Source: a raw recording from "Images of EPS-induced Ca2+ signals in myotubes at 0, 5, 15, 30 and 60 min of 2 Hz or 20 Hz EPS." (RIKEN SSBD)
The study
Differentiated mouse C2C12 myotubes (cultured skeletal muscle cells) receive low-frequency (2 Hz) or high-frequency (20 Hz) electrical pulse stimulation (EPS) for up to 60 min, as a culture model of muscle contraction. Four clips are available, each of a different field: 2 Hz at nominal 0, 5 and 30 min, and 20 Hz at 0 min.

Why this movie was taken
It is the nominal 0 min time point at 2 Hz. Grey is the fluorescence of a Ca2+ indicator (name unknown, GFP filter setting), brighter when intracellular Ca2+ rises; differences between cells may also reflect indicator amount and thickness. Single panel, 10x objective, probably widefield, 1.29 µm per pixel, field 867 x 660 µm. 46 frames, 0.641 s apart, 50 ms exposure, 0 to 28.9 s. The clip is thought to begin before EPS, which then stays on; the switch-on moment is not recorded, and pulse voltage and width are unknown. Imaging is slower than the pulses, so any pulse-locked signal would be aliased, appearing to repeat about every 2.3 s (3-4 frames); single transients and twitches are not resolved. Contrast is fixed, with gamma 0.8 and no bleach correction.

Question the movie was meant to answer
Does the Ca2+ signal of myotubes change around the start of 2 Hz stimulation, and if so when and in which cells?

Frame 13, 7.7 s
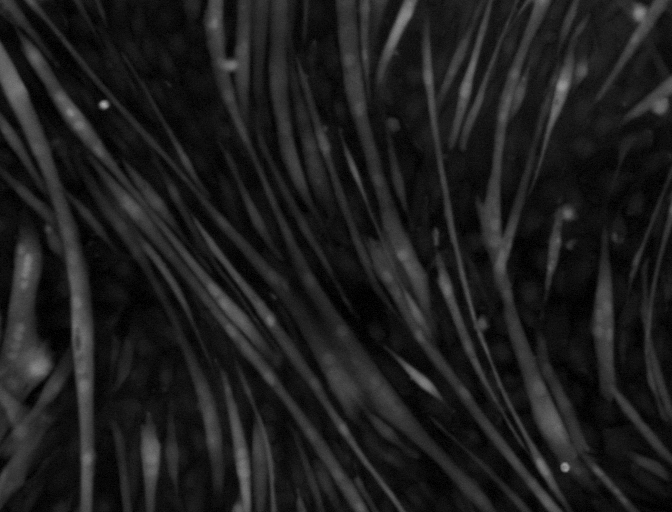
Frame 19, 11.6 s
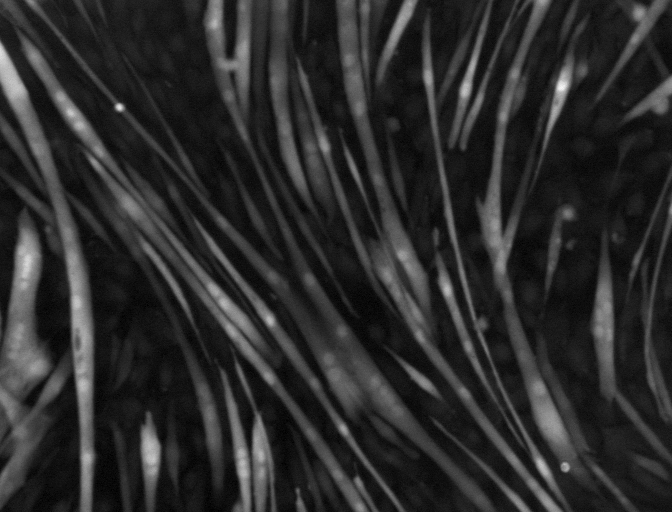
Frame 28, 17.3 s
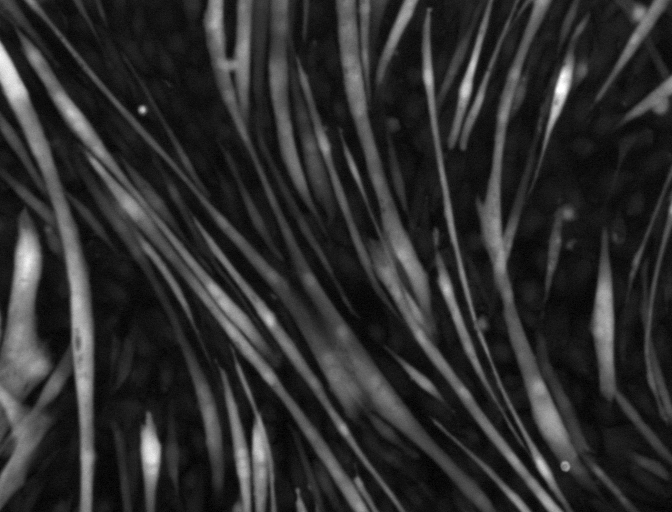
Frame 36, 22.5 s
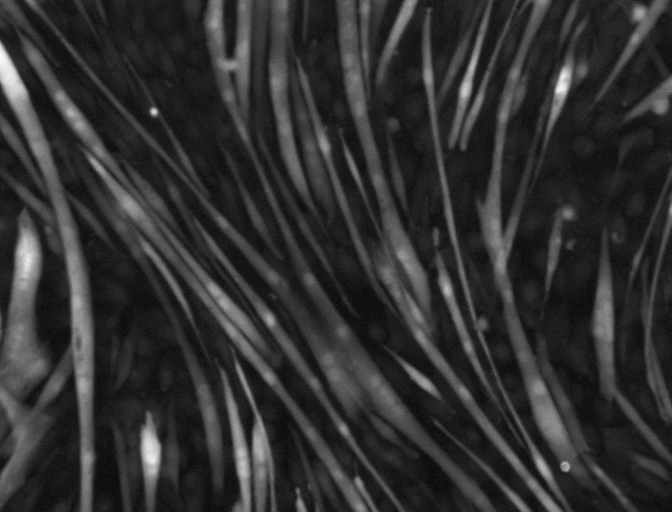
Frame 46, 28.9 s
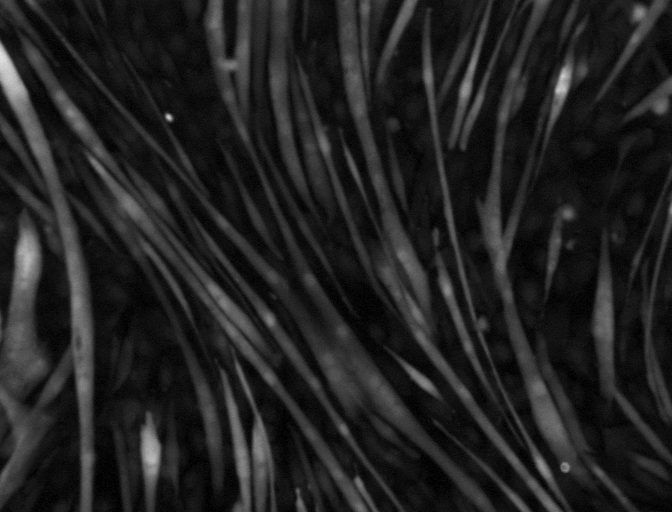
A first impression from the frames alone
The onset frame may isolate the residue of the very first pulse. Seen: response peaks fall about every 3.3 frames, so pulse phase nearly repeats every 10 frames. Frames 33 and 43 (20.6 and 27.0 s) are low points just before a peak, and the notes put a dip at frame 23. Frame 13 (7.7 s) likewise precedes the 8.3 s rise. Inference: if the train was regular from its start, frame 13 was also caught late in a cycle, with only one pulse between it and the quiet frame 12. Its signal would then be what remains after one release. The same-phase dips at 20.6 and 27.0 s are clearly brighter, so these frames could measure accumulation per cell without resolving a transient. It would also explain why nuclei stood out at 7.7 s: the cytosol was already falling.

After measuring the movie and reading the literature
One frame may catch the first pulse's residue
In the one recorded start of 2-per-second shocks, a single frame probably shows muscle cells about 0.4 s after the first shock that worked, with roughly half the calcium-dye signal seen at the same moment of later cycles, but no record of the shocks exists to prove it.

What does one pulse leave behind in a myotube, and how much builds up as pulses continue? The first reader proposed that frame 13 catches the residue of pulse one. The test that would settle this, a trigger record, does not exist for this clip, and there is only one 2 Hz onset, in one field. One available test went against it: fits that ignore frames 11-13 prefer no pulse before frame 13 in 25 of 27 regions.

The observation itself is firm. With frame 12 kept out of the baseline, 0 of 27 responding regions are raised at frame 12 and 25 at frame 13; 26 of 27 are dimmer at frame 13 than at all three same-phase dips, with a median 45% of frame 23. Regions were picked as later responders, so this says nothing about silent cells.

Could processing make this? Pooling, gamma and background were varied. The result stands without gamma correction (25 of 26 regions dimmer, median 51%), without field movement or repeated frames, and frame by frame with no time averaging. Widefield projection and merged regions do limit per-cell claims. Slow sampling creates the apparent 2.1 s rhythm, and the argument uses that aliasing openly.

The timing argument mostly holds. Folding shows a fast rise and slow fall. If the train was regular from its start, one pulse fell between frames 12 and 13, about 0.41 s before frame 13. Nuclei lag the cytosol, so their ratio tells time since a pulse: frame 13 reads late in a cycle (pooled 1.44; rising frames 1.22-1.31). Per spot, 135 of 176 exceed the next frame, close to 144 and 147 in later pairs. The same sawtooth appears in both other 2 Hz clips and not at 20 Hz. The clock was calibrated on a running train, and picking spots on peak frames weakens the contrast.

Including frames 11-13, one prior pulse fits best in 25 of 27 regions. Equal releases adding up predict frame 13 within 30% in 17 of 27; 8 lie above and 2 below. So build-up is a sufficient outline, not an exact account, and changing release per pulse is untested.

Cause and mechanism are inferred: a regular start, no ineffective earlier pulse, and summed tails. Indicator signal is not free calcium.

Nearest work opened: pulse-locked Fluo-8 signals in C2C12, slow 888 ms decay in human myotubes, and lagging nuclear transients in cardiomyocytes. Together they make the result expected. What is left is a usable probable single-pulse frame and an internal clock in an aliased clip. The source paper was not found.

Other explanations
1. First effective pulse was not the first delivered (weak or blocked start): about 12%; images cannot exclude it.
2. Irregular start or more than one pulse, off the grid, before frame 13: about 10%. An extra on-grid pulse should leave 25-30 units in frame 12 (seen -1.2); an off-grid one is not excluded.
3. Frame 13 on a rising edge: about 6%. Against: pooled nuclear ratio 1.44 against 1.22-1.31 on rising frames, and 130/176, 131/176, 133/176 spots exceed frames 17, 27, 37. For: the resting ratio is 1.33 and the clock was calibrated on a running train; with spots chosen on peak frames the contrast shrinks (1.41 against 1.33-1.35).
4. Artefact: about 2%. The rise is confined to myotubes and survives without gamma correction.
Separate question, may coexist: release per pulse changes. Growth (staircase) may apply in 2/27 regions below prediction; in 8/27 above it, the first release may have been larger or the tail slower. So 'accumulation alone' is sufficient only approximately.

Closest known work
Nearest: PMC3534077 (opened, passages read): C2C12, Fluo-8, 1 Hz pulses; Ca2+ synchronised with pulses and mean fluorescence about doubled. Same cells and stimulus type; the passages read do not compare a first pulse with later ones. 
PMC4545874 (opened, passages read): human myotubes, decay time constant 888 ms against 146 ms in adult fibres; predicts residue and build-up at 2 Hz. Different species and a 70 Hz train.
PMC4405540 (opened, passages read): nuclear Ca2+ transients slower than cytosolic in electrically paced mouse cardiomyocytes; explains the nuclear lag. Different cell.
PMC13394671: abstract opening only, not opened.
Left as new: only the use of one under-sampled onset frame plus same-phase frames, with a nuclear ratio as internal clock, in one field.

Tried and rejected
Against the reading: fits without frames 11-13 choose no earlier pulse in 25/27 regions; 41/176 nuclear spots do not follow the pooled ratio at frame 13 (but 32 and 29 of 176 also fail in later control pairs); 1/27 regions has frame 13 above frame 43; frame 13 exceeds the equal-release prediction by a median 21%; choosing spots on peak frames shrinks the nuclear contrast. The clock is shallow late in the cycle, interval 0.59-0.97.
Dropped: sinusoid phase fit (sawtooth waveform); median per-nucleus ratio at frame 13 (undefined); my earlier '27/27' as the sole onset count, since frame 12 lay inside that baseline. Regions with a higher 13/14 ratio also fall more slowly later (Spearman 0.57, p = 0.002, n = 27): consistent, not decisive. Searches on aliasing and on summation gave no closer case.

